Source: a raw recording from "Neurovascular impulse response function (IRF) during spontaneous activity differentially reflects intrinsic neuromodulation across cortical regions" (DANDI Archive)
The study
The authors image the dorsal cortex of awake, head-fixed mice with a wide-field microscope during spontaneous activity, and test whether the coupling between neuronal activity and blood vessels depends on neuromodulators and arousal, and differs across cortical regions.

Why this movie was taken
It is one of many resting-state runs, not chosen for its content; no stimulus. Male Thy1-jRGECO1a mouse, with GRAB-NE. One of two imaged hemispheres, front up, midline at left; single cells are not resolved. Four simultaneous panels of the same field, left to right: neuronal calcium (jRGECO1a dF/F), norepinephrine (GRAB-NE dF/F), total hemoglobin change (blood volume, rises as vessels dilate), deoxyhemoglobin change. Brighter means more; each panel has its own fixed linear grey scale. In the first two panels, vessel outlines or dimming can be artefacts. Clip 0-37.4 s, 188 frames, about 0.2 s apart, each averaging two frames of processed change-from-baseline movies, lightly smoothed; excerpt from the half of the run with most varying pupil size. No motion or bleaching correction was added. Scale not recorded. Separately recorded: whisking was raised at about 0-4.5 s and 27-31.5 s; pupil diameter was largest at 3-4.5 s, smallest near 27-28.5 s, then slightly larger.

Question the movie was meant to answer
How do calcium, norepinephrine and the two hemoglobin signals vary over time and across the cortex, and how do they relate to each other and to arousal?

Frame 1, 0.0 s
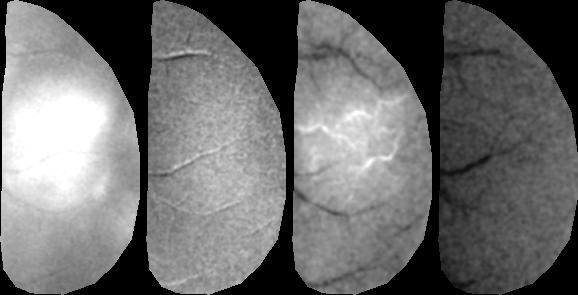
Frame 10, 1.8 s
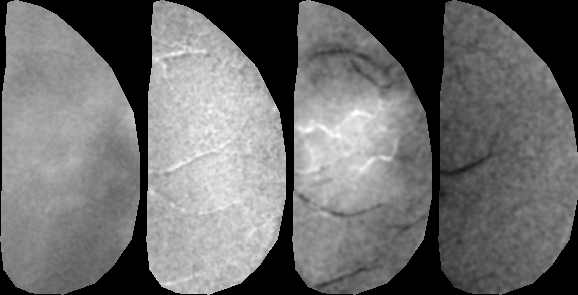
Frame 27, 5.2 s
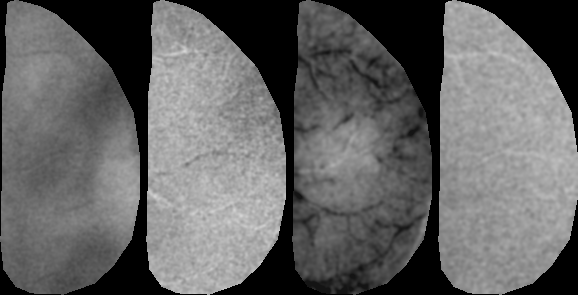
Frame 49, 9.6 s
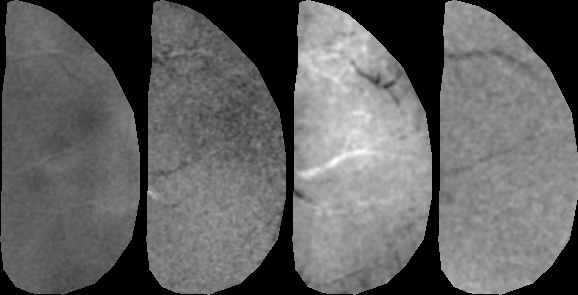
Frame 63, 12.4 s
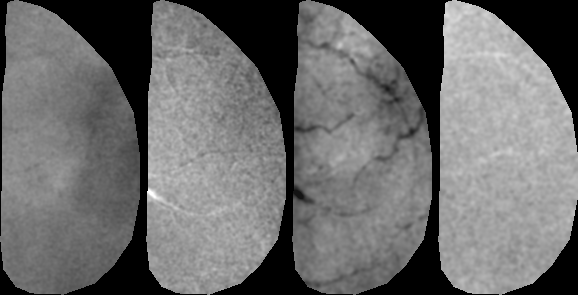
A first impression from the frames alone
Two kinds of large dilation: a whisking-linked one that washes out much deoxyhemoglobin and a low-arousal one that fills the whole arterial tree but washes out little. Frames show: around whisking (0-4.2 s, 28.8 s), blood volume rises mainly in central tissue and vessels, yet deoxyhemoglobin becomes very low and the midline veins reach the display floor. At 17.4-18.0 and 35.2-35.4 s, nearly every artery is brighter and more extensive, including lateral, posterolateral and frontomedial branches, but deoxyhemoglobin falls only moderately and the veins become thin, mildly dark lines. Blood volume alone therefore does not predict washout. Established: dilation normally raises flow and lowers deoxyhemoglobin. Inference: the low-arousal events may relax large pial arteries with less gain in capillary flow, may start from an accumulated deoxyhemoglobin load, or may end before washout completes; arousal may add flow through raised blood pressure or heart rate. The notes treat deoxyhemoglobin as a near inverse of volume and do not separate these classes.

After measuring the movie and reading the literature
Whisking lowers deoxyhemoglobin beyond what blood volume predicts
One of two quiet dilations cleared nearly as much deoxygenated blood as a whisking one, so the proposed two classes fail, but in all 10 whisking bouts in four testable clips deoxygenated blood was lower than blood volume predicted, much as already published for running mice.

The tests that would settle the mechanism cannot be run: breathing, flow, heart rate and locomotion are not in these clips. What can be tested is whether quiet and whisking dilations share one relation between blood volume (HbT) and deoxyhemoglobin (HbR).

The first reader's contrast is partly visible. The two quiet dilations, near 17-18 and 35.4 s, fill the whole hemisphere; the whisking ones are mostly central. HbR is about -3 uM around whisking and only -1.25 and -0.5 after the quiet events. But a low level is not a large washout. HbR had risen above +3 uM before the 17-18 s dilation and then fell 4.1 uM, near the 4.7 uM of the 28 s whisking event. One of two quiet events therefore contradicts the claim; only 35.4 s is weak, and it lies close to the common curve.

A kernel trained on quiet frames predicted both held-out quiet troughs within about 0.6 uM, but missed the whisking troughs at 28.6 and 3.8 s by 2-3 uM, under all twelve settings tried. A model with starting level agreed, though less strongly at 1.0 s. The unusual events are thus the whisking ones.

Across four testable runs, HbR lay below prediction by more than the quiet error in 10 of 10 whisking bouts and 6 of 35 held-out quiet windows. This is two mice only, and three runs are one mouse. Against it, some quiet windows in rec_16123980 misfit as much as its bout did, Thy1_301 showed no gain over shifted controls, and adding calcium left the excess in only 5 of 10 bouts: four of five in Thy1_186, one of five in Thy1_307. Local activity may be enough in the latter.

Could the data handling have produced it? Averaging two frames cannot create changes lasting seconds, but hides heartbeat and breathing. Wide-field images sum over depth and mix arteries, tissue and veins, so vessel labels are approximate. Clips were chosen for variable pupil and last 37 s, which enriches arousal; the main clip begins inside a bout, so its first event has no baseline. Display clipping understates venous falls. Spectral crosstalk is untested.

The nearest opened paper, PMC6893036, already shows cortex-wide oxygenation without matching volume increase during running, with a role for breathing; PMC8802326 generalises it to movement. The dataset's abstract offers noradrenergic constriction as another contributor.

Verdict: the level difference is real, the proposed quiet-event mechanism is unsupported, and the remaining whisking effect resembles known physiology whose cause is untested here.

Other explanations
1) Starting level or lag alone. For: it accounts for much of the 18 s versus 28 s contrast. Against: residual -2.37 uM at 28.6 s with starting level modelled, and R2 0.59 to 0.88 with whisking. As a full account 15%.
2) Neural-activity-linked flow gain with little volume change. For: calcium removes the excess in 4 of 5 Thy1_307 bouts, and the residual-whisking correlation in Thy1_301 and Thy1_307. Against: excess stays in 4 of 5 Thy1_186 bouts. The calcium trace may carry hemoglobin correction error, so this test is soft. Main cause 35%.
3) NE constriction holding HbT down while flow persists. For: in rec_16123980 HbT falls while NE is high near 13-16 s and HbR fell 3.85 uM over 11.6-14 s with HbT falling in all pixels; the record's abstract links NE to constriction. Against: that interval was below my whisking threshold; causality untested. 20%, not exclusive.
4) First reader's 'large arteries dilate with little capillary flow'. Against: tissue HbR falls 4.12 uM at 17-18 s. For: only the 35.4 s event, whose held-out misfit (0.55 uM) is close to quiet rms (0.49). Capillary flow untested. <10%.
5) Motion, clipping, display. Against: shifts <=0.5 px, clipping <0.7%. Spectral crosstalk between fluorescence and absorption cannot be tested from these files. About 5-10%.

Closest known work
NEAREST: PMC6893036 (Zhang 2019; opened). Same: in awake head-fixed mice, behaviour raises oxygenation (HbO-HbR, tissue and arterial oxygen) across cortex while volume rises only regionally and is flat or lower frontally; respiration correlates with oxygenation at rest too. Differs: locomotion, with respiration measured, and no HbT-to-HbR kernel. What is left as new: whisking bouts and the residual after volume, possibly after calcium; small.
PMC8802326 (opened): review; movement-linked respiration raises oxygenation independently of local dilation.
PMC11931294 (opened): locomotion causes an early HbT drop in large draining veins; resembles the dark midline veins, but concerns HbT rather than HbR.
PMC11177117 (search result only, not opened): four-channel wide-field system with two reflectance channels.

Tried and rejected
Fall-per-volume ratio as class marker: overlaps. Pixelwise dHbT-dHbR intercepts: -4.5 and -3.3 for whisking, -2.8, -0.7 and -1.5 for quieter events, but r only -0.2 to -0.6, so not a clean test. Pupil as predictor of the residual: inconsistent, -0.60 to +0.06. Bout test in Thy1_301: set aside for too few quiet frames. Washout-model parameters vary widely between movies, so only fit gain and residuals are used. Not runnable: respiration, flow, heart rate, locomotion, whisking finer than 1.5 s, behaviour for rec_16124028. Two more searches found nothing closer.

